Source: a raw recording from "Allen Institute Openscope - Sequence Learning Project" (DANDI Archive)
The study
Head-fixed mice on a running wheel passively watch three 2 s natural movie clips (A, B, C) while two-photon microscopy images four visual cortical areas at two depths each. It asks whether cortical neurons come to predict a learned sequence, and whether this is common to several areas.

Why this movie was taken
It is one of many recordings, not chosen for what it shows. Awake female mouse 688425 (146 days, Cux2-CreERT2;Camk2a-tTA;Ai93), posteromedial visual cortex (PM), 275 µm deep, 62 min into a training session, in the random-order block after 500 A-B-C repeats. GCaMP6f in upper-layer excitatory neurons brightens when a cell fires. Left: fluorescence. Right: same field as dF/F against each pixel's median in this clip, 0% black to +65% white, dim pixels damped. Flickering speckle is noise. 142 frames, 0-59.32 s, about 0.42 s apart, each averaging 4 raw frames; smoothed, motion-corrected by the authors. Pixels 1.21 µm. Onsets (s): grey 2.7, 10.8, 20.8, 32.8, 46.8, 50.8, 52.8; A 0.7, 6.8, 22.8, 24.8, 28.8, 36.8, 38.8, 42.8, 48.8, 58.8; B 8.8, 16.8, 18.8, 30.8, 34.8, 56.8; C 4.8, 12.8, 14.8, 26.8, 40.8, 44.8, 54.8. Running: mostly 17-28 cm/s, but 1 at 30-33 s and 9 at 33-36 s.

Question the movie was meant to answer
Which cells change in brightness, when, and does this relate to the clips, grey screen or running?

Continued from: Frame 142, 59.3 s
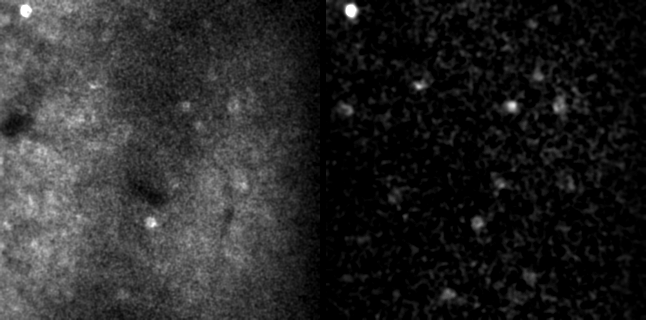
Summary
PM upper-layer excitatory neurons work as a sparse, changing population. A few cells fire, calcium binds GCaMP6f, their somata brighten, and most fade within about a second as others take over. Responses to the same clip or to grey resembled each other more than responses to different stimuli did, and individual cells kept their place in time: one group fired about 1.1 s into C (5.9, 13.9 s, weakly at 16.0 s), a top neuron in the middle of B, a top-left neuron in A. Grey was sparser but not silent: a soma below the vessel fired 1.0-1.3 s into four grey periods (3.8, 11.8, 21.9, 34.1 s), and the vessel-side cell followed near the end of three (4.6, 12.6, 22.7 s) and was active late in the grey at 0.0 s. After about 35 s both fell silent in grey, and C recruited other cells, including the soma below the central gap, which fired from 42.1, 45.9 and 56.0 s. Diffuse signal was highest in B and C and lowest in grey, by several percent, as clip-driven neuropil would be. By 59.3 s the central soma was still fading while a top-left neuron, active since before A, was at its brightest.

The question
The movie answers this partly. Scattered individual neurons change, mostly in brief bursts. The best B link is a top neuron that fired 0.9-1.3 s into B at 17.7, 19.8, 32.0 and 58.1 s, faintly at 35.8 s and not in the first B, and essentially nowhere else. A top-left neuron fired in five of nine complete A clips (7.6, 24.4, 26.1, 37.9, 40.0 s), at variable times. Two different left-edge neurons fired in mid-C, one at 5.9 and 13.9 s, the other at 42.1 and 56.0 s. A lower-left neuron fired as five of seven C clips ended, whatever came next. Running explains little, because ensembles changed at steady speed and strong bursts occurred near rest at 32.0-32.4 s, but one stop cannot exclude modulation. Sequence prediction was not shown: cells at clip ends fired with several different successors, and repeats are few.

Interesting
First, the cells representing a stimulus turned over within the minute. The first three C clips resembled one another (pairwise correlation 0.2-0.4) but not the last three, which again resembled one another; the first three grey periods behaved alike (0.4-0.7), later ones not. A was steadier, with 6.8 and 38.8 s still similar. Focus and position stayed stable, and C changed before the stop in running. Confidence is moderate that turnover occurred, low about cause: arousal, attention or adaptation are candidates, and changes in behavioural state can contribute to apparent drift (PMC9481246). In mouse V1, natural movies evoke temporally precise but stochastic episodes (PMC8397750), which could also add to it. Pupil and running records across the whole block would test this.

Second, the ordered grey pair may mark elapsed time after a clip ends or growing expectation of the next. Confidence is moderate for the repeat, low for meaning, since it was lost in the last three grey periods. Varying grey duration would separate these.

Third, the soma below the central gap fired at the same phase of the last three C clips, and its two longest signals outlasted C by seconds, with its processes brightening too. Persistent spiking is plausible, with moderate confidence; slow calcium clearance could contribute, while a focus shift is unlikely. Spike inference or targeted electrophysiology would decide.

